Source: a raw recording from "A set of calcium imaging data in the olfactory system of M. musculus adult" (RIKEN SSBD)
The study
In vivo two-photon GCaMP imaging at several stages of the mouse olfactory system, comparing activity during nasal airflow (natural breathing, artificial sniffing or continuous flow) and during odors at several dilutions.

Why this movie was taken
It is one odor trial of many, not chosen for what it shows. A living, tracheotomized adult mouse receives octylamine 1:100 (name and dilution inferred) for 12 s under artificial sniffing, one cycle per 0.6 s (inferred). GCaMP3 (brighter when calcium rises) reports mitral/tufted cells, probably their dendrites in glomeruli (inferred). Both panels show the same 334 x 24 µm strip, 0.66 µm per displayed pixel, enlarged 3x. Top: lightly smoothed fluorescence, fixed contrast. Bottom: dF/F against the 48-53 s mean, 4 µm blur: black no change, red +30%, yellow +80%, white +150% or more, blue -25%, cyan -50%. The 282 frames, 0.099 s apart, each average 3 scans and cover 48.0-75.8 s of an 81 s recording. Odor onset is not recorded; about 55 s is inferred, so offset would be near 67 s. No sniff trace; no motion or bleaching correction; detector offset not subtracted.

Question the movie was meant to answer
Does mitral/tufted calcium signal change around the odor period, where in the strip, and with what time course, including any relation to the sniff cycle?

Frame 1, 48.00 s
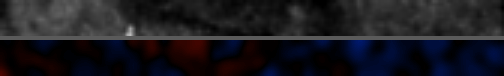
Mitral and tufted cells are the output neurons of the olfactory bulb. Each typically sends an apical dendrite into one glomerulus, where its tuft receives glutamate from sensory axons that all express the same odorant receptor. Periglomerular and short-axon cells, driven by the same input, can inhibit these tufts, so an odor may raise calcium in one glomerulus and lower it in another. Airflow alone can also drive sensory neurons, some of which are mechanosensitive, so artificial sniffing may already impose a rhythm before octylamine arrives. With about six frames per sniff, that rhythm could be resolved if GCaMP3 follows it.

GCaMP3 fills two brighter territories, each roughly 80-100 µm across and so glomerulus-sized, at opposite ends of the strip; they are probably dendritic neuropil. The dimmer zone between them holds fewer labelled processes or lies partly outside the focal plane. A small bright profile at the edge of the first territory could be a tufted-cell body or a thick dendrite.

The network is probably at its pre-odor baseline. Calcium departs only weakly from the reference, slightly up in patches of the first half and slightly down toward the far territory. A single frame cannot separate sniff-driven activity from noise or slight movement, and no odor response is evident.

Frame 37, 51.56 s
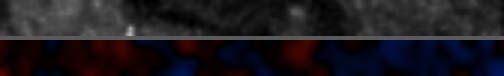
The bulb is at its pre-odor baseline, but the far territory already follows the sniff. Its mitral/tufted calcium swings about 5% either side of reference once per 0.6 s, from roughly -7% to between +3% and +8%, with crests near 48.9, 49.5, 50.1, 50.7 and 51.3 s. The cycle average barely moves, so this is a rhythm around a stable level and not a standing deficit. Sideways tissue movement at that period is under 0.1 µm, so it explains little; movement in depth cannot be excluded.

The mid-strip process carries a weaker rhythm (about 3%) and the first territory a fainter one (1-2%), both roughly half a cycle out of step with the far territory. A shared brightness change would not reverse sign between them. Mechanosensitive sensory axons could excite one glomerulus on each inhalation, while in other work inhalation sometimes lowers glutamate release in a glomerulus, likely because clean air enters the nose [PMC8059884]. Mitral and tufted cells also prefer different sniff phases [PMC7378796]. Without a sniff trace, inhalation cannot be assigned to either peak.

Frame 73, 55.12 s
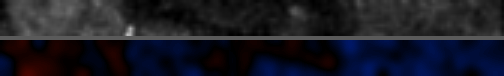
Neither territory shows an odor response yet; the sniff rhythm simply continues. Far-territory calcium still crests about every 0.6 s, at +5% near 52.5, 53.1 and 53.6 s, and falls to -4 to -7% in between, while the first territory stays within about 5% of reference. The mid-strip process wavers more slowly as well and sits a few percent low by 54-55 s.

The far territory's cycle average slips by only about 2% over these seconds, its last crest before 55 s barely approaching reference. Repeat trials with the same odor show slips of similar or smaller size before their responses, so bleaching or slow focal drift is a sufficient explanation and odor-evoked inhibition is not needed. Adaptation of airflow-driven input remains possible.

This regular rhythm gives a yardstick: a real response should exceed about 5-7%, or appear at the wrong point of the cycle. Odor delivery, receptor transduction and GCaMP3 could each add delay, so silence at the inferred onset is not informative.

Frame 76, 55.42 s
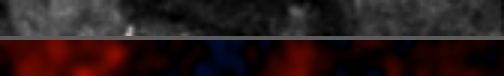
The mitral/tufted network is probably beginning a response. Within 0.1 s of 55.32 s, calcium rises to about +11% in the first territory and about +10% around the process in the dim zone. Each exceeds every earlier excursion there (about +5% and +7%).

Timing argues against the ordinary sniff rhythm. The far territory rises to only about +2%, on schedule for its usual crest, whereas the other two sites normally sit low when the far territory is high. Their joint rise now is therefore out of place for the airflow-driven baseline, and suits the first octylamine-laden inhalation reaching sensory neurons whose axons feed both glomeruli. The inferred onset has just passed.

Movement is a poor explanation, since the small bright profile at the edge of the first territory keeps its position to within a fraction of a micrometre. One frame cannot prove a response: an odor signal should grow or persist over further cycles.

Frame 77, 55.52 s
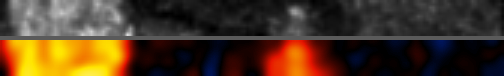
Octylamine has now very probably reached the sensory neurons, and the mitral/tufted tufts in the first territory are responding together. Their calcium jumps in 0.1 s from about +11% to roughly +70%, far beyond any earlier swing. The same fine bright spots keep their places and simply brighten, so movement is a poor explanation. Such a steep, territory-wide rise suggests a synchronous volley from odorant-driven axons; in other work, electrical coupling and glutamate spillover among tufts of one glomerulus help synchronize them.

The process in the dim zone rises at the same time, to about +40-50% across some 45 µm, so it probably belongs to a second, smaller or partly out-of-focus glomerulus with a responsive receptor. The unsubtracted offset makes comparing the two amplitudes unsafe.

The far territory stays near reference, so its small rise at 55.42 s was not the start of a comparable response. This selectivity favors odor over shared airflow drive. Persistence over further sniffs is still untested.

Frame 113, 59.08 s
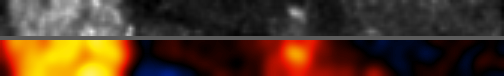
The odor response is sustained and strongly paced by the sniff. First-territory tufts surge past the top of the +150% scale at 55.8 s, probably to about +180% judged from the fluorescence itself, then rise and fall once per 0.6 s. Crests decline to about +140% at 57.0-57.6 s and +111% at 58.8 s, troughs from +134% at 56.1 s to +73% at 59.1 s. The mid-strip glomerulus follows nearly in step, with swings about two-thirds as large. Each inhalation therefore probably brings a fresh volley of odorant-driven input, and GCaMP3 can follow it.

Crests and troughs both fall, so the decline is a true change of envelope. Sensory neuron adaptation, GABAergic feedback onto axon terminals, or periglomerular inhibition could each cause it; a shared time course does not identify which.

The far territory drops about 6% below its pre-odor level within a second of onset, keeps a smaller half-cycle-opposed rhythm, and recovers mostly by 59.1 s. Repeat trials show the same dip (3-5%), so weak, brief suppression is likely. In other work such suppression usually accompanies reduced glutamate input [PMC8059884], although lateral inhibition is not excluded here. The weak dip beside the first territory could equally be drift.

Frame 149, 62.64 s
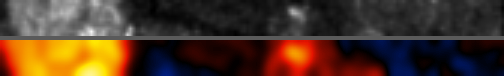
The response settles toward a near-plateau while keeping its sniff rhythm, so odor-driven input is probably arriving with every inhalation. First-territory calcium averages about +94% per cycle at 59.4 s and +82-85% by 61.4-62.4 s, swinging between crests near +101-113% and troughs near +61-71%. The rhythm keeps almost constant size while the average eases, so sniff-by-sniff drive persists through adaptation.

The mid-strip glomerulus swings by about 12% either side of an average that dips to +46% near 60.5 s and returns to about +55% by 62.4 s. Its recovery slightly precedes any in the first territory, hinting at glomerulus-specific adaptation or inhibition, though the difference is small.

Within the first territory, one patch near its inner border stays highest. It may hold more strongly driven dendrites, or simply less out-of-focus background.

The far territory is back near reference and still rises when the responding glomeruli fall, so the early suppression has largely ended. A small patch at its near border now stays around +9%; repeat trials show a bump in the same place, so it may be weakly recruited, but slow tissue shift remains an alternative. The weak dip beside the first territory also recurs and has the same ambiguity.

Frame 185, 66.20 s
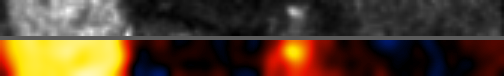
The two odor-responding glomeruli regain activity late in the odor period, so mitral/tufted output is not simply adapting. First-territory calcium averages about +86% per cycle near 63.4 s, steps up at 64.1 s when one sniff's crest reaches +119% instead of about +100%, and averages about +110% around 66.1 s. Troughs rise as well, from about +68% to +98%, so the whole envelope lifts while the 0.6 s rhythm continues. The mid-strip glomerulus climbs more gradually, from about +47% to +65%.

Because the dim zone between them does not brighten similarly, a general intensity change is unlikely. Stronger delivery or inhalation, or weakening inhibition, could lift both sites. The first territory's sudden step is not repeated in the same way in other octylamine trials, whereas the gradual mid-strip climb appears in most, so the two rises may have partly separate causes.

The far territory keeps its small opposed rhythm close to reference, and the weak flank dip stays small, so neither supports strengthening inhibition. No odor-offset decline is visible yet.

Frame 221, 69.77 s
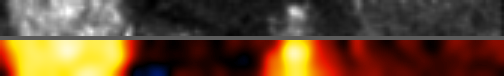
The bulb changes state near the inferred odor offset: calcium stays high but loses most of its sniff pacing. In the first territory the cycle average dips to about +91% at 67.3 s and returns to +110-115%, yet the rhythm shrinks from about 15% either side at 67 s to 9% at 68.2 s and about 4-6% by 69 s. The mid-strip glomerulus does the same while its average climbs from about +65% to +100%.

Between 67.2 and 68.0 s the far territory steps from about -5% to +8% and then stays raised on average. All these changes recur near the same time in the repeat trials, which points to a stimulus event about 12 s after onset, probably odor offset or a switch of flow, and makes random focal drift unlikely. A stimulus-linked movement remains possible, since the tissue also shifts by a few tenths of a micrometre.

GCaMP3 followed each sniff moments earlier, so lingering indicator signal cannot hold this level. The far territory's faint rhythm persists, suggesting that sniffing continues. Odor retained in the mucus, after-discharge in the mitral/tufted network, or release from inhibition could sustain tonic calcium; inhalation-paced delivery alone should have kept the rhythm.

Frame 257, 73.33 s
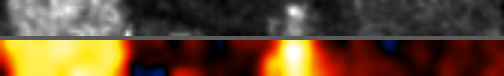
The two responding glomeruli hold a high, almost unpaced plateau, with no decay 6 s after the inferred offset. First-territory calcium averages +110-117% per cycle until about 72.5 s, then eases to about +105%, with only a small remnant of its rhythm. The mid-strip glomerulus rises from about +110% to +125% and levels off, its brightest core reaching about +140%, without a consistent 0.6 s rhythm. Tufts in both sites probably still receive depolarizing drive, but that drive is no longer clearly parceled by inhalation. After-discharge, lingering octylamine or changed airflow could provide it; a brief rebound looks less likely.

The mid-strip site now exceeds the first territory, reversing their early ranking, and repeat trials do the same. This makes a chance change of focus less likely and favors a real difference between glomeruli in receptor sensitivity, adaptation or local inhibition.

The far territory remains about 3-6% above reference without growing and keeps a faint sniff rhythm, its crest now somewhat earlier in the cycle than during odor. Sniffing therefore probably continues. Beside the first territory, the recurring dip lies next to a small rise, which suits slight tissue displacement better than surround inhibition.

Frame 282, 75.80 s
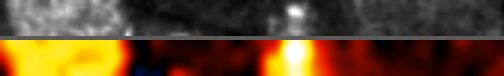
The two responding glomeruli remain strongly active to the end of the movie, almost 9 s after the inferred odor offset, but their time courses diverge. First-territory tufts decline from about +105% to +83%, with no sniff rhythm left that can be told from noise. The mid-strip glomerulus instead holds at about +120-130%, its core near +150%. Repeat trials show the same divergence, so glomerulus-specific adaptation, inhibition or input is more likely than chance focal drift.

Both sites followed individual sniffs while octylamine was arriving, so slow GCaMP3 decay cannot explain why calcium is now steady. The drive itself has probably become tonic, as after-discharge or odor held in the mucus might make it; steady calcium still need not mean steady firing.

The far territory stays slightly above reference, between about +3% and +10%, and retains a faint 0.6 s rhythm. Airflow therefore probably still reaches the nose. No return to baseline is seen, so whether these tufts are recovering slowly, or still responding to residual odor, remains unresolved.

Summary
Mitral and tufted cells send dendritic tufts into glomeruli, where sensory axons sharing one receptor excite them and local interneurons can inhibit them. Before odor, the far territory's calcium swung about 5% either side of reference once per 0.6 s sniff, with weaker rhythms roughly half a cycle out of step elsewhere. Between 55.32 and 55.52 s, tufts filling one glomerulus-sized territory rose to about +70%, and a mid-strip site, probably a second glomerulus, to +40-50%. The abrupt, selective onset fits octylamine-driven sensory input.

The first territory passed +150% at 55.8 s, then swung about 18-20% either side of an average that fell to about +82% near 61.4 s and recovered to about +110% near 66.1 s. The mid-strip site swung by about 12-15%. The far territory dipped briefly by about 6%. From 67 to 69 s the responding sites lost most of their sniff rhythm yet stayed high, while the far territory rose by about 7%. By 75.8 s the first territory had eased to +83%, and the mid-strip site had reached about +130%.

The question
The movie answers most of this. Calcium clearly rises near the inferred onset, in the first territory and the mid-strip site: compare 55.42 with 55.52 and 55.91 s. The response peaks, sags, partly recovers and is still high at 75.80 s, so no return to baseline is seen. Modulation at the sniff period is clear: compare 62.25 s (between crest and trough) with 62.64 s (trough). It is strong during odor and opposed in the far territory, and it fades in the responding sites after about 67 s. Repeat octylamine trials show the same broad sequence. Phase relative to inhalation is unknown because there is no sniff trace. Without an odor record, after-discharge, retained octylamine and changed flow cannot be separated. The far territory's early dip and late rise recur across trials but are small; the dip beside the first territory is not a secure response.

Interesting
1. Sniff pacing collapses near the expected offset while calcium stays high. The indicator followed each sniff shortly before, so the drive probably became tonic. The change is certain and repeats; its cause is not. A photoionization detector, a flow record and simultaneous axonal glutamate or calcium imaging would separate residual odor from after-discharge in the bulb.

2. The far territory's rhythm opposes that of the responding glomeruli, and it dips at odor onset. Inhaled clean air can lower ongoing glutamate release in some glomeruli [PMC8059884], and mitral and tufted cells prefer different sniff phases [PMC7378796]. The rhythm is convincing; movement in depth is not excluded. Clean-air sniffing at several flow rates, with a structural marker, would test it.

3. The mid-strip site starts weaker but ends above the first territory, in repeat trials too. Glomeruli may differ in adaptation, inhibition or input. The divergence is convincing, though the unsubtracted offset makes absolute comparison unsafe. Offset-corrected volumetric imaging across dilutions, with local GABA receptor block, would test whether inhibition sets the order.

